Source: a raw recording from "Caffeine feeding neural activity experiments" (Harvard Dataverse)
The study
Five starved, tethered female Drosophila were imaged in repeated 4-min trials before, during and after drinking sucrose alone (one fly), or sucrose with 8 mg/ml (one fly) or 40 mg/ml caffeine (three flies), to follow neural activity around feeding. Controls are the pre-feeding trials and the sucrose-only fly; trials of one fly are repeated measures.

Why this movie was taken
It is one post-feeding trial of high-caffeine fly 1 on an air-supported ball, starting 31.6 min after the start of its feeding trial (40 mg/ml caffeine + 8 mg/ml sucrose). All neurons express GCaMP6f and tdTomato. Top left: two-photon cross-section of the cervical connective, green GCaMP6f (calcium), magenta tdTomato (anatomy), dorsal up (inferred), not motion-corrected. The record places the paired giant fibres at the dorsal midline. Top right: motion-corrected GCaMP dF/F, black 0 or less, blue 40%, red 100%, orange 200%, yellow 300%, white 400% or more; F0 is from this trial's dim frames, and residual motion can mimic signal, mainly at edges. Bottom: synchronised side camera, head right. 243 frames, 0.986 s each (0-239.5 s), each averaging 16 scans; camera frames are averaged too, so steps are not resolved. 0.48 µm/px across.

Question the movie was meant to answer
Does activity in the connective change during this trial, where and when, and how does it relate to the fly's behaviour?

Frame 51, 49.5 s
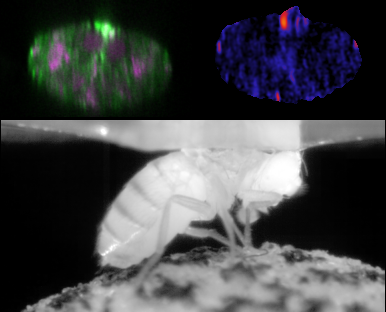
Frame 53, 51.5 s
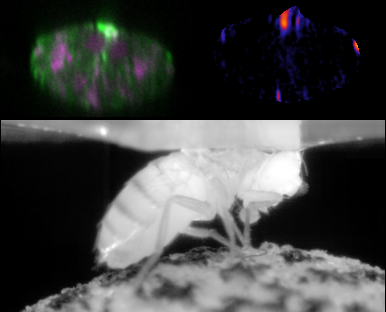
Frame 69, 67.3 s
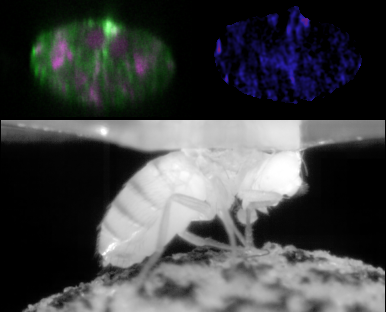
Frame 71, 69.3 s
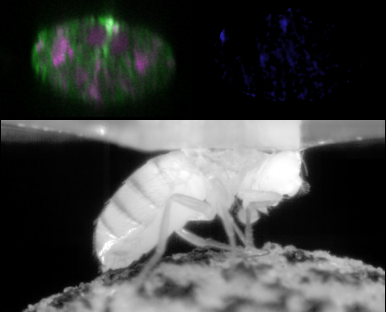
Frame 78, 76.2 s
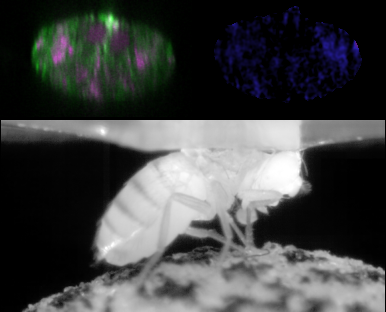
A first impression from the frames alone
Ventral midline axons switch on quickly and hold for about 11-22 s. The spot is near 100% dF/F at 47.5-54.4, 170.2-177.2 and 197.9-202.9 s and absent at 81.2-163.3 s apart from a brief flicker. Its three bouts start within a second or two, hold a plateau, then fade. It stays on while broad activity comes and goes and through both abdominal extension and retraction. Inference: a persistent, latch-like channel, perhaps internal state, gut or feeding-related feedback, or tonic muscle control. GCaMP decay alone is too fast to explain such plateaus. Two of the three bouts fall in the last 80 s, so the rate may be changing, but three events cannot show it.

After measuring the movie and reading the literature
A nerve fibre that switches on for seconds
In one trial of one fly that had drunk a strong caffeine solution, a tiny spot at the underside of the nerve bundle between brain and body switched on three times within about two seconds, stayed bright for about 12 to 23 seconds and switched off, and no movement seen from the side accounted for it.

What cannot be tested comes first: no other trial of this fly is available, so neither recurrence of this axon nor any link to feeding or caffeine can be examined, and only one camera view at one-second averaging exists.

What is seen is clear. At the ventral edge of the bundle joining brain and nerve cord, one small spot lies near baseline for most of the trial. Three times it jumps to 58-91% dF/F within one or two seconds, holds a roughly level top, and falls over a few seconds. The bouts last 14.8, 22.7 and 11.8 s. The first reader's description holds for all three.

Edges breed artefacts, so I used the uncorrected, unmasked raw panel, aligned on tdTomato alone. The spot is there (r 0.93). GCaMP rises 79%, tdTomato 7%, flanking tissue 1% in ratio. In 22 off frames with equally high tdTomato, GCaMP stays at baseline. The largest tissue shift gives no bout. This is very probably neural calcium in one or a few axons; that anatomy is inferred.

Several measurements temper the reading. Clipping flatters the baseline: the raw ratio creeps from 0.59 to 0.69 before the first bout. One-second bins could merge a rapid burst train into a plateau. And the spot is not wholly independent: the rest of the connective is slightly more active during bouts (7.7 against 5.4%; r 0.24, exceeded by 0 of 213 time shifts), although many global peaks pass with the spot off.

No visible movement accounts for the bouts: a joint regression does no better than shifted data (R2 0.23 against 0.23), while the same test detects whole-connective activity. The nearest hints are head-tip motion over 10 s (p 0.05 uncorrected) and a mid-leg posture (p 0.09). With three events this null is weak. 'Latch-like', visceral, or feeding feedback are untested guesses.

The pattern appears at 1 of 20 spots here and 0 of 225 in five other movies, whichever of six settings is used; two of those movies are dominated by waves and say little.

The passages read in the source paper concern the whole connective and its waves; its figures and movies could not be seen. The nearest result, opened, is that of ascending neurons that count proboscis extensions over more than 10 s (PMC10076225); they ramp and follow behaviour. Sustained state-like axonal activity is known. What is left is a step-like ventral case, in one trial, without an identified cause. The same spot across this fly's other trials, at 16 Hz and with all cameras, would decide.

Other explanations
1. Motion, focus or mask-edge artefact (about 4%). For: it sits at the edge; tdTomato +7% and r 0.44; local vertical warp r 0.19. Against: raw panel without mask, GCaMP +79% against tdTomato +7%, 22 off frames with equally high tdTomato show no GCaMP rise, largest shift gives no bout.
2. A bright green object drifting into the plane (about 3%). Against: same place, similar height, three times. Not formally excluded.
3. Proboscis-extension ascending neurons integrating over more than 10 s (about 10%). For: time scale; head-tip motion averaged over 10 s has r 0.36, p 0.05, the best of 30 spot tests, uncorrected. Against: those neurons ramp slowly, this steps in 1-2 s; no head-tip motion before onset 1, and the large dip at about 50 s comes after it.
4. Ventral head-grooming descending neurons (about 5%). For: medial-ventral location. Against: no foreleg-to-head grooming in the frames viewed around the bouts.
5. Posture or leg signal (about 15%). For: a mid-leg posture patch r 0.35, p 0.09; mid-leg motion at frame 168, one frame after onset 2. Against: no mid-leg motion above baseline at onsets 1 and 3; far-side legs poorly seen.
6. Weak participation in a whole-connective state (about 10% as the full cause). For: r 0.24, 0 of 213 shifts. Against: global dF/F peaks at about 17% without steps, and many global peaks occur with the spot off.
7. Caffeine wave (about 3%). No large wave in this trial.

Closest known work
Nearest: PMC10076225 (Chen et al. 2023, passages opened). Ascending neurons in the same connective encode rest, walking, grooming and, for PE-ANs, the number of proboscis extensions over more than 10 s. Same: preparation and tens-of-seconds activity. Differs: tied to behaviour, and PE-ANs ramp. Left as new: one ventral spot with 1-2 s onset and 12-23 s bouts and no behaviour found, in one trial.
PMC9605690 (descending populations 2022, passages opened): ventral descending neurons encode head grooming, including a medial-ventral pair; some medial or lateral ones encode rest. Differs: behaviour-locked.
PMC9411199 (source, passages opened): connective-wide caffeine waves.
PMC6197219 (Chen et al. 2018, passages opened): moonwalker neurons imaged in the connective; transient, behaviour-related events.
PMC7787663 (pC1d/e, abstract only): minutes-long female state, in the brain.
PMC5027282 and PMC4068981 (hugin, larva, abstracts only): leads only.

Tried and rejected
Edge/mask/motion artefact: rejected. Abdomen, legs, head tip and ball, 1-20 s windows: no relation beyond chance; head tip at 10 s p 0.05 uncorrected. A common movement before all three onsets: none seen. Full independence from the rest of the connective: my first reading, not upheld (r 0.24, 0 of 213 shifts). A co-active partner at (112,95): rises to about 30% in bout 1 only. Repeat in other flies: 0 of 5 movies. Changing bout rate: three events cannot show it.

Could processing have made it? One-second averaging could turn a fast burst train into a plateau and hides onset times below 1 s. Clipping at 0% makes the baseline look flatter than it is. Per-trial F0 affects the percentage, not the timing. Motion correction and mask cannot explain it, since the raw panel shows it.

